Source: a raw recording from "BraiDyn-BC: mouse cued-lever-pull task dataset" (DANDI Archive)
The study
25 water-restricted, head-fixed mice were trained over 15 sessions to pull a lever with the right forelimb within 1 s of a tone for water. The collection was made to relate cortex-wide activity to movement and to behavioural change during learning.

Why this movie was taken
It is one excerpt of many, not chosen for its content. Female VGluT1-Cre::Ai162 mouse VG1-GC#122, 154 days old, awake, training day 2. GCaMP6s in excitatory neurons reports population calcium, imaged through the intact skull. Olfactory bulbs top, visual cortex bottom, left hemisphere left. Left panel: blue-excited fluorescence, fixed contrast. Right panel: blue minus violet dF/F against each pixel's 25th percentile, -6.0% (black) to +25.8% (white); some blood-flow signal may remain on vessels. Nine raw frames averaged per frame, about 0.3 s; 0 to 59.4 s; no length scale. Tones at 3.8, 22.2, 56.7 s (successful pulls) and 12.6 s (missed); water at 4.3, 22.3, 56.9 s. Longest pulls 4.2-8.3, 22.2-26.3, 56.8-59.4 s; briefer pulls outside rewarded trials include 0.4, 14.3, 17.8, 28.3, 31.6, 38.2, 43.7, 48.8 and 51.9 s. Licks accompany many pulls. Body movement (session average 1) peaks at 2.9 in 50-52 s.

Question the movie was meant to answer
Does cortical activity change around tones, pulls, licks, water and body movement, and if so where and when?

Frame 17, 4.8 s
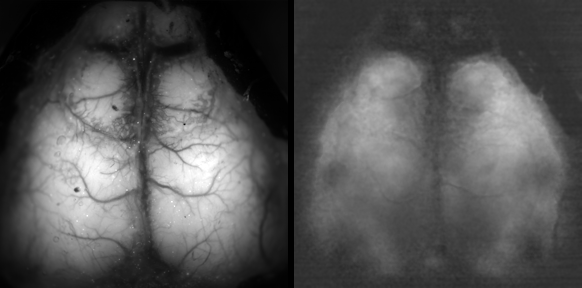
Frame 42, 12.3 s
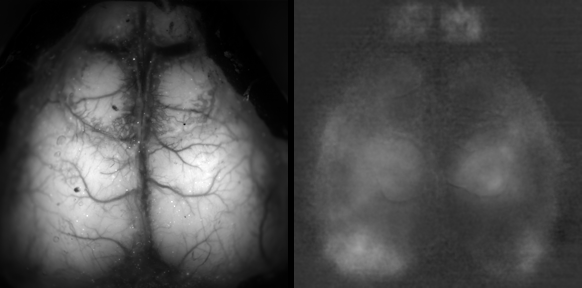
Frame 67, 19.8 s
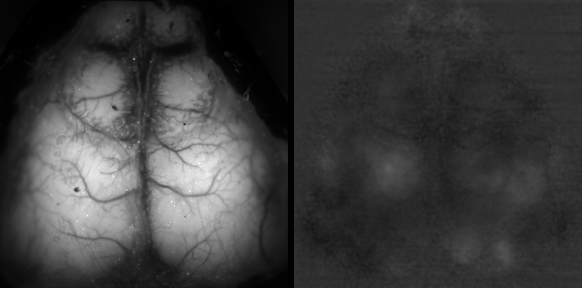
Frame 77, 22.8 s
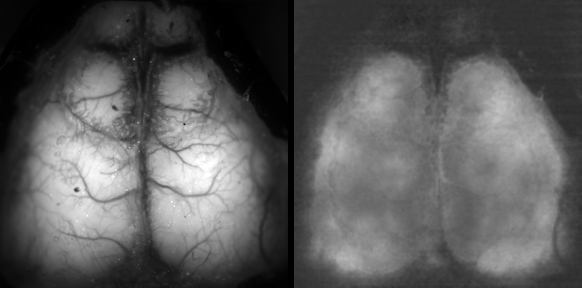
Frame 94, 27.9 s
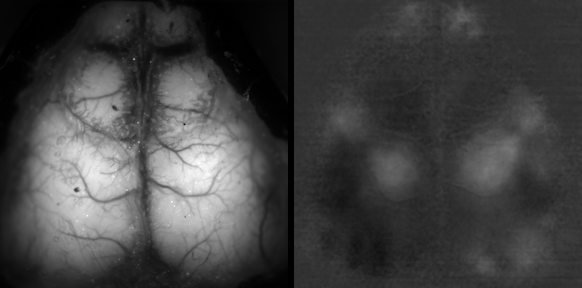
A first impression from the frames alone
The core of the medial limb patches seems to skip the cortex-wide burst and switch on about 0.6-0.9 s later, so the burst and the limb response may be two separate drives. Seen: compact paired holes sit in this territory at 3.3 s while frontal and posterior cortex rise. Oblique limb bands are still dim at 38.4 s while motor and lateral cortex are bright. At 22.8 s the right patch has a darker centre inside broad activity, and at 40.8 s the left patch looks dimmer in its middle than at its rim. The same territory is the brightest or a standout focus at 23.7 s and 41.4 s, and it outlasts everything else to 42.3 s. Known: GCaMP6s decay can prolong a signal, but it cannot make one region start late or rise again while its neighbours fall. Inference: a broad movement or arousal signal may reach surrounding cortex first, with the limb core waiting for ascending limb or postural feedback. Active gating of limb input during stillness is another possibility. At 3.3 s most of the negative value comes from the blood-flow subtraction, so the holes are weaker evidence than the late onset.

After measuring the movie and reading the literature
Body-sense cortex often joins movement bursts late
In four head-fixed mice, a patch on each side of the cortex, probably the hindlimb and trunk area, rose and fell with body movement, and before many but not all lever pulls it lagged behind the rest of the cortex, which had already begun to rise.

The first reader proposed that paired medial patches, probably hindlimb and trunk cortex, skip the cortex-wide burst around a lever pull and switch on 0.6-0.9 s later. The strong form fails. At 40.8 s the patch is as bright as its ring, and the median onset delay is about 0.1 s, below the 0.3 s frame. In uncorrected blue the core is more than 0.1 s behind its ring in 32 of 78 bursts over six movies, and ahead in 2; the rest are indistinguishable.

A weaker form stands. The dark paired holes at 3.0-4.2 s and 38.1-38.4 s are in the pixels and survive in blue recovered from the left panel, although their depth below baseline is mostly violet subtraction. In blue the core is near its quiet level: it is not recruited, rather than switched off. The first burst shows a clear late start (frame 2: core -1.0%, front +9.5%), and at 41.1-41.4 s the core rises again while its neighbours fall.

I then chose the core in one half of each clip and tested the other half, in blue, re-zeroed to quiet frames. Of 77 pulls, the surround was already up in 48; the core was lower in 31 and higher in 6. This is uneven: 25 of 30 in three movies, but 2 of 7 in the movie that prompted the idea and 1 of 6 in rec_16130720, where 3 were higher. It is a frequent pattern, not a rule.

The body-movement link is firmer. In 12 of 12 held-out halves, from four mice, core-minus-ring rose with body movement (rho 0.58-0.91; at most 1 of 27 circular shifts as large). In rec_16130760 the core follows movement while the surround does not. I infer a local movement-linked signal partly separable from a broad one. Whether it is sensory feedback, motor command or efference copy is untested: movement is known only in 2 s bins, raw full-rate frames and limb mapping are not available, and the area name is inferred from position.

Processing matters. Averaging nine raw frames hides any true latency below 0.3 s; violet subtraction deepens the holes; the 25th-percentile baseline could offset the core, but quiet core-minus-ring is positive in all six movies. One minute per session limits the counts.

The nearest paper I opened, on self-initiated lever pulls, reports a negative phase before pulls and finds limb cortex the most informative area. The source text notes similar onsets with slight regional differences. What is left is the compact low patch within a rising surround, which I did not find in ten searches. It is a modest new case of a known kind.

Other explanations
A. One common drive, larger and slower in the core. For: threshold delays near 0 in most movies; first rise often in the same frame. Against: second rises while neighbours fall, held-out movement link, rec_16130760 split. 20% as the whole story.
B. Blood-flow subtraction. For: negative absolute values are mostly violet, and mean holes shrink in blue in main (-0.53 to -0.22), rec_16130720 (-1.07 to -0.48), rec_16130876 (-1.15 to -0.76). Against: blue holes in rec_16130760 -3.28, rec_16130772 -1.97, rec_16130841 -2.14. 5% for the effect as a whole. Blue itself still contains blood-flow signal.
C. Active gating or suppression in stillness. For: body movement 0.1 in 2-4 s. Against: blue core in hole frames stays above its quiet 5th percentile in all six movies and near quiet in the two closest (main, rec_16130841). 12%.
D. Baseline choice. A longer-active core has a raised 25th percentile, which could fake a low core. Against: quiet core-minus-ring in blue is +0.09 to +1.05 in all six movies, and the lag remains after re-zeroing to quiet frames. Under 5%.
E. Image motion or light scatter: bilateral, similar place in 4 mice; under 5%.

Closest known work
Nearest: PMC9671502 (opened). Same: self-initiated lever pulls, negative phase before pulls, somatosensory limb cortex generally the most informative area. Differs: seconds-long phase in whole areas. Left as new: a compact bilateral low patch inside an already rising surround, with a later movement-linked rise.
PMC8186564 (opened): MOp/MOs rise in anticipation while movement is reduced; no limb-patch result in passages read.
PMC8285666 (opened): orofacial sensorimotor cortex is transiently deactivated while licking is withheld; differs by body part and true suppression.
PMC12871110 (opened): associative motifs lead spontaneous forepaw movement by about 1 s; no limb-core delay seen.
PMC10120783 (opened): cortex-wide activation around locomotion onset; no core/surround timing seen.
PMC10097678 (opened): passive forelimb displacement drives forelimb S1 and M1, so feedback is plausible; forelimb only.
PMC13738511 (opened, abstract only): resting rotation phase predicts cue-evoked pulls; no regional detail.
PMC12307678 (opened): source.

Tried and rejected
Skipping the burst: rejected. A 0.6-0.9 s onset delay as a rule: rejected. Pure correction artefact: rejected by recovered blue. Pure GCaMP decay: rejected by second rises, though not every movie has them: core-up/others-down versus opposite steps are 7/3, 6/2, 8/2, 2/3, 1/2, 5/5, so three movies do not support it. Deconvolution (0.7 s decay assumed): core drive continues at +0.6 to +0.9 s but first rises in the same frame as the surround. My earlier claim that core lies below ring just before pulls in every movie is dropped: it rested on averages against shifted pull times, and fails by count here (2/7) and in rec_16130720 (1/6).

